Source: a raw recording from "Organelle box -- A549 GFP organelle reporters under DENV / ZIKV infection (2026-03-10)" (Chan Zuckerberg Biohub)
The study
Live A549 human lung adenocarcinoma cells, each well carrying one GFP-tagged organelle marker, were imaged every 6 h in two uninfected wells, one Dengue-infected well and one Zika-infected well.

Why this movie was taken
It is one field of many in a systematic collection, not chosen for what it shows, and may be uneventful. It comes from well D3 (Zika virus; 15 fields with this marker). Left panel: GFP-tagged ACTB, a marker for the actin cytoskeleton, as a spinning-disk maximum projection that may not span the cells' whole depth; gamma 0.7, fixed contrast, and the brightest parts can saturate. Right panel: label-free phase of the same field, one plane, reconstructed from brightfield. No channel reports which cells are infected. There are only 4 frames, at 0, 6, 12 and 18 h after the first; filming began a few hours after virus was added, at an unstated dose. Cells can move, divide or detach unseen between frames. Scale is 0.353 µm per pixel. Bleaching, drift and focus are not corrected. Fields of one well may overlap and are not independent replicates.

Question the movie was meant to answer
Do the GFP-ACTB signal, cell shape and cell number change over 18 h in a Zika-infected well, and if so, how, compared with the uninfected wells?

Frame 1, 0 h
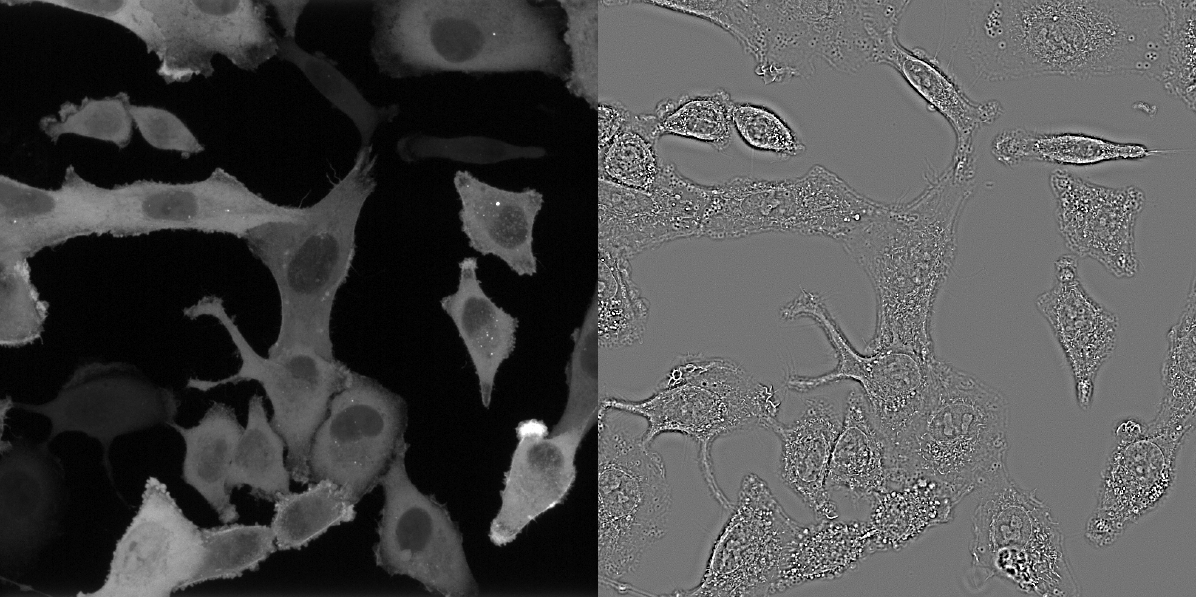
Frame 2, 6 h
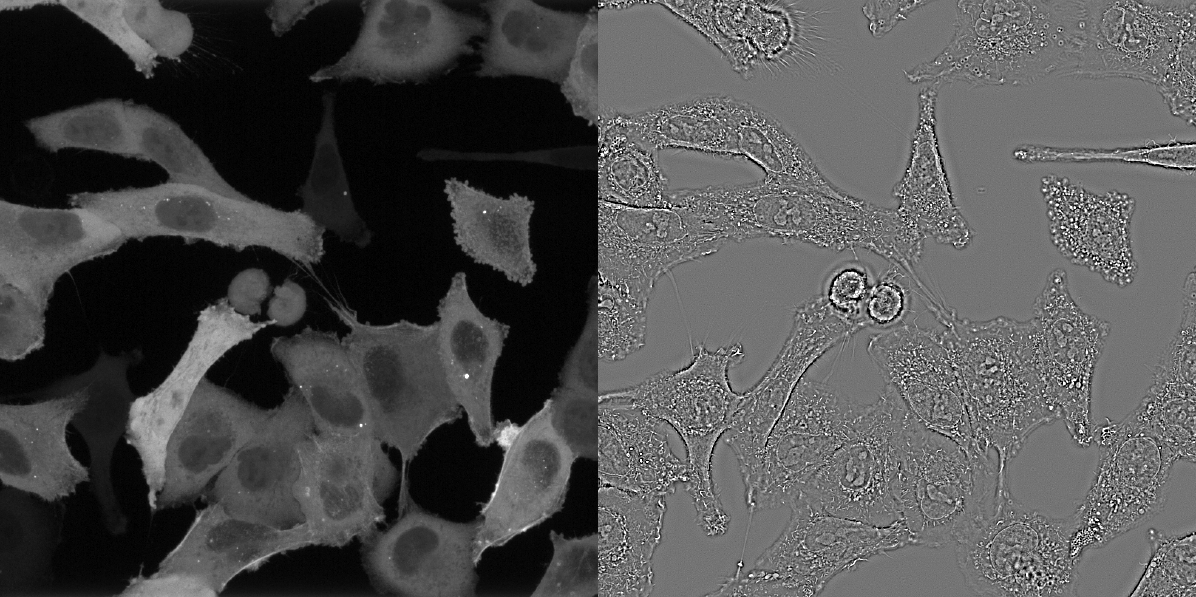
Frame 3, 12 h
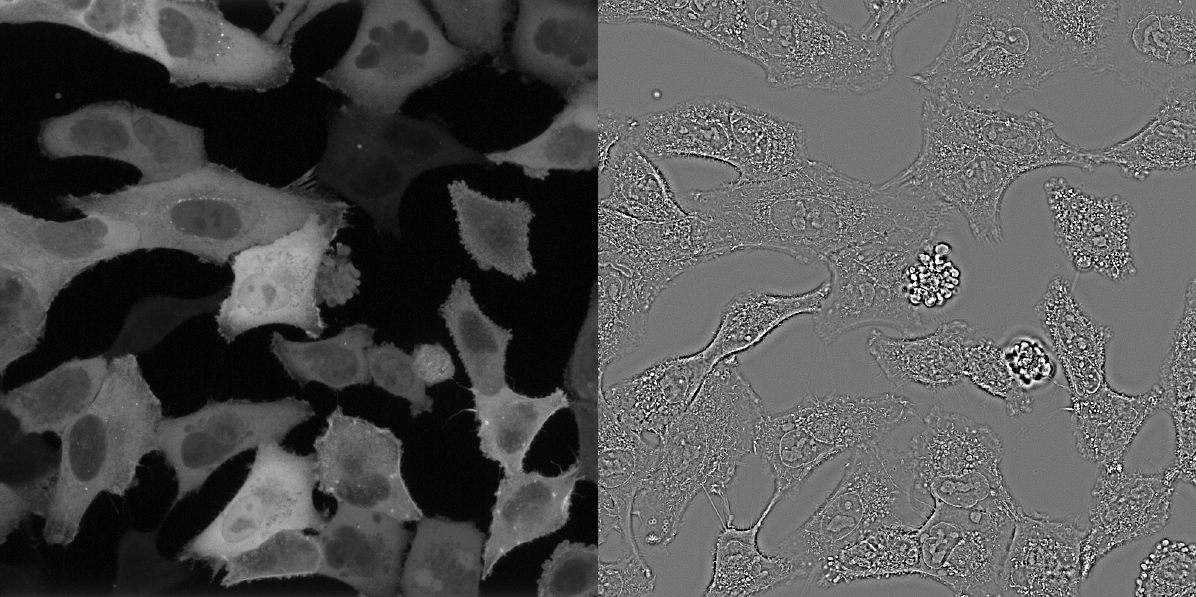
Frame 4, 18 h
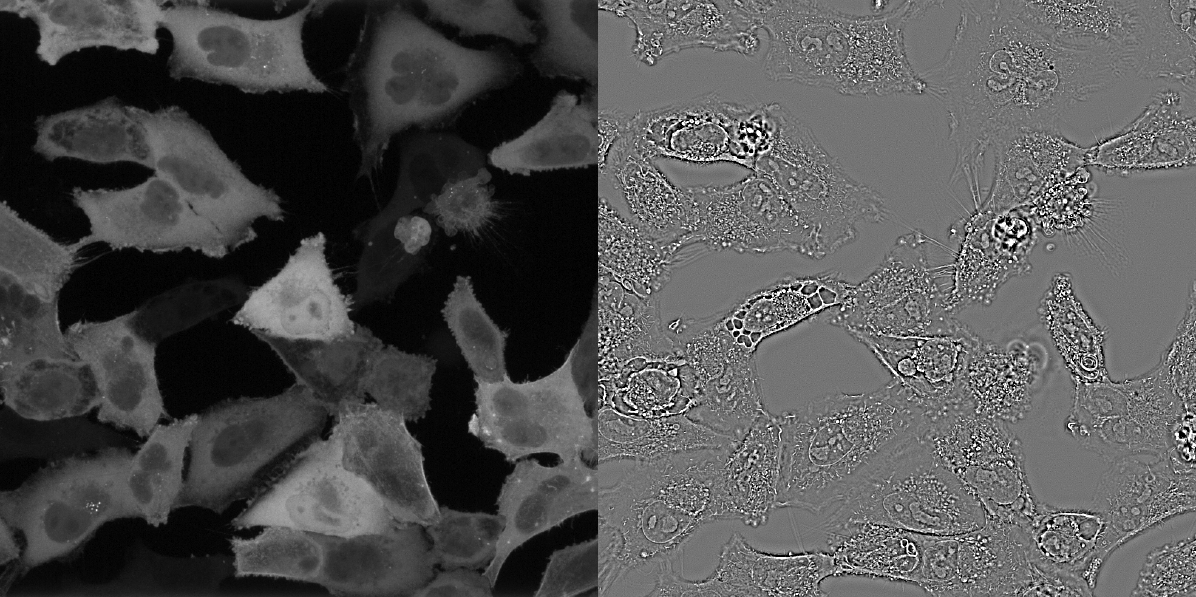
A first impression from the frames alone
Foam-like vacuolation at both ends of a still-spread cell within one 6 h interval. Seen: the cell is thin and smooth at 12 h. At 18 h tightly packed clear compartments fill both ends and leave a less vacuolated middle, while the cell stays attached and elongated. Known: Zika can cause ER-derived vacuolation before paraptosis-like death. Inference: the closely packed, faceted compartments suggest swelling of many compartments or of a connected membrane system at once, rather than a few fused endosomes. Intact attachment suggests actin is not the first system to fail. Infection is not marked, and macropinosomes or stress could look similar.

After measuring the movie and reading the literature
An attached cell fills with clear, foam-like vacuoles
In one field of a Zika-exposed well, one still-attached lung cancer cell went from smooth to packed with clear, foam-like compartments within six hours; one similar cell was seen in the one Dengue field opened and none in two uninfected fields, too few to say whether the virus caused it.

What cannot be tested comes first: infection, ER identity, fluid uptake, cell fate and a blind frequency. No channel or later frame supplies them.

What is seen is one striking cell. At 12 h a dim, narrow A549 cell has granular contents and no visible vacuoles; at 18 h the cell in the same gap is packed with clear, bright-walled polygonal compartments at both poles and along one margin. The spared 'middle' is the nucleus with adjoining granular cytoplasm. At the three large right-pole vacuoles GFP is also low, about 0.43-0.64 of the surrounding ring, against 0.89 for the nucleus. A maximum projection cannot create such holes, but it could hide small ones at 12 h, as could the single phase plane; the 18 h state is therefore firmer than the sudden onset. The footprint does not shrink (457 to 516 µm²).

One similar cell, not foamy at 12 h, appears in the Dengue field. ZIKV_9 has none and ZIKV_14 one unclear case. Two uninfected fields have none at 18 h. So 2 of 4 virus fields are positive against 0 of 2 mock, a split chance gives 40% of the time, and the main field was chosen for the event. The counts do not show a virus effect. An automated detector did not help: at its looser setting ZIKV_9 scored highest without a foam cell, and a mock cell at 0 h had a cluster of 6 hits against 7 in the target.

ER-derived vacuolation in Zika-infected cells is published (review passages; related vacuolation in myoblasts, a check, and neural progenitors), and the late timing fits. But faceting does not identify ER: any packed vacuoles flatten against each other. The vacuoles are peripheral, and probably the same cell had ringed clear compartments at a ruffle at 0 h, gone by 6 h. Macropinosome or endolysosome swelling is nearly as likely as ER, and sporadic stress is not excluded. Intact attachment says little about actin, because GFP-ACTB here is too dim and diffuse.

The record has no paper and does not mention vacuoles. The primary Zika report could not be opened. The finding is best filed as a probable new instance of a known type of vacuolation, cause untested. An ER marker, a fluid-phase tracer and viral antigen staining, counted blind across all 62 fields (15 Zika, 16 Dengue, 31 mock), would decide it.

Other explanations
1. Macropinosome or endolysosome swelling, 35% as origin (with or without virus). FOR: peripheral position; ringed clear compartments at a ruffling edge of probably the same cell at 0 h; in mock U1_1 at 0 h the looser detector found a cluster of 6 hits, close to the target's 7, in the area of a ruffled cell; A549 can undergo drug-induced methuosis (abstract). AGAINST: the 0 h compartments are gone at 6 h and none is seen at 12 h. Faceting does not discriminate: any tightly packed vacuoles become polygonal.
2. Non-viral stress, phototoxicity, osmotic effect or sporadic dying cell, about 40-45% as cause. FOR: one clear cell per affected field; no infection marker; a rounded dead-looking cell in mock; counts compatible with chance. AGAINST: none of this form in the two mock fields at 18 h.
3. Lipid droplets, under 5%: droplets are usually bright in phase; these are darker than cytoplasm.
4. Phase artefact, overlap or multilobed nucleus, under 3%: three large vacuoles are also dark in GFP and the nucleus is seen separately. A mock multilobed nucleus is a look-alike.
Origin and cause are separate questions, so the percentages of 1 and 2 are not meant to add up.

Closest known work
Nearest opened: PMC6971992 (review, passages read). Same: summarises time-lapse and EM of extensive ER-derived vacuoles in Zika-infected cells ending in paraptosis-like death. Differs: infection and ER origin were identified there; here neither is.
PMC5470047, Monel et al. 2017 (the primary report): attempted, not in the open collection, NOT read; known only through citing papers, one of which names HeLa cells, fibroblasts and astrocytes.
PMC7508361 (passages read): vacuolation in Zika-infected human myoblasts by EM at 48 h; different cell, fixed.
PMC9555206 (passages read): membrane-delimited vacuoles in Zika-infected neural progenitors at 9-16 h, more at 72 h; different cell, EM.
PMC9431523 (passages read): Zika in A549, impedance falls from about 24 h with rounding; no vacuoles in the returned passages.
PMC13288479 (opened; 'vacuol' and 'paraptosis' not found): Zika and West Nile in A549, aggresomes.
Abstracts only: PMC9267113 (drug-induced methuosis in A549); PMC8121593 (dengue exposure, monocyte vacuolation).
Left as new: at most, a label-free 12-18 h before-and-after view in one A549 cell of a Zika well and one of a Dengue well.

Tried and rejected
Automated vacuole detector: not adequate for prevalence. Stricter version, 18 h hits: main 17, ZIKV_14 8, DENV_8 6, ZIKV_9 1, mocks 0 and 0, but it found only 6 of about 15-20 target vacuoles. Looser version, 18 h hits: ZIKV_9 57 (more than the main field, with no foam cell there), main 55, ZIKV_14 48, DENV_8 32, mocks 20 and 8; its largest cluster was 7 in the target but also 6 in mock U1_1 at 0 h, and 6 in ZIKV_9, ZIKV_14 and DENV_8 at 18 h. So cluster size at the looser setting does not set the target apart. Hits follow granularity and cell density and were not normalised to cell number.
GFP ratios at detector-found left-pole vacuoles were contaminated by a neighbour and set aside; large right-pole vacuoles were measured by hand-placed discs, which were chosen by eye.
A third mock field could not be opened (limit). 'Actin is not the first system to fail' cannot be tested: GFP-ACTB in this cell is dim and mostly diffuse. Cell denominators were not counted.

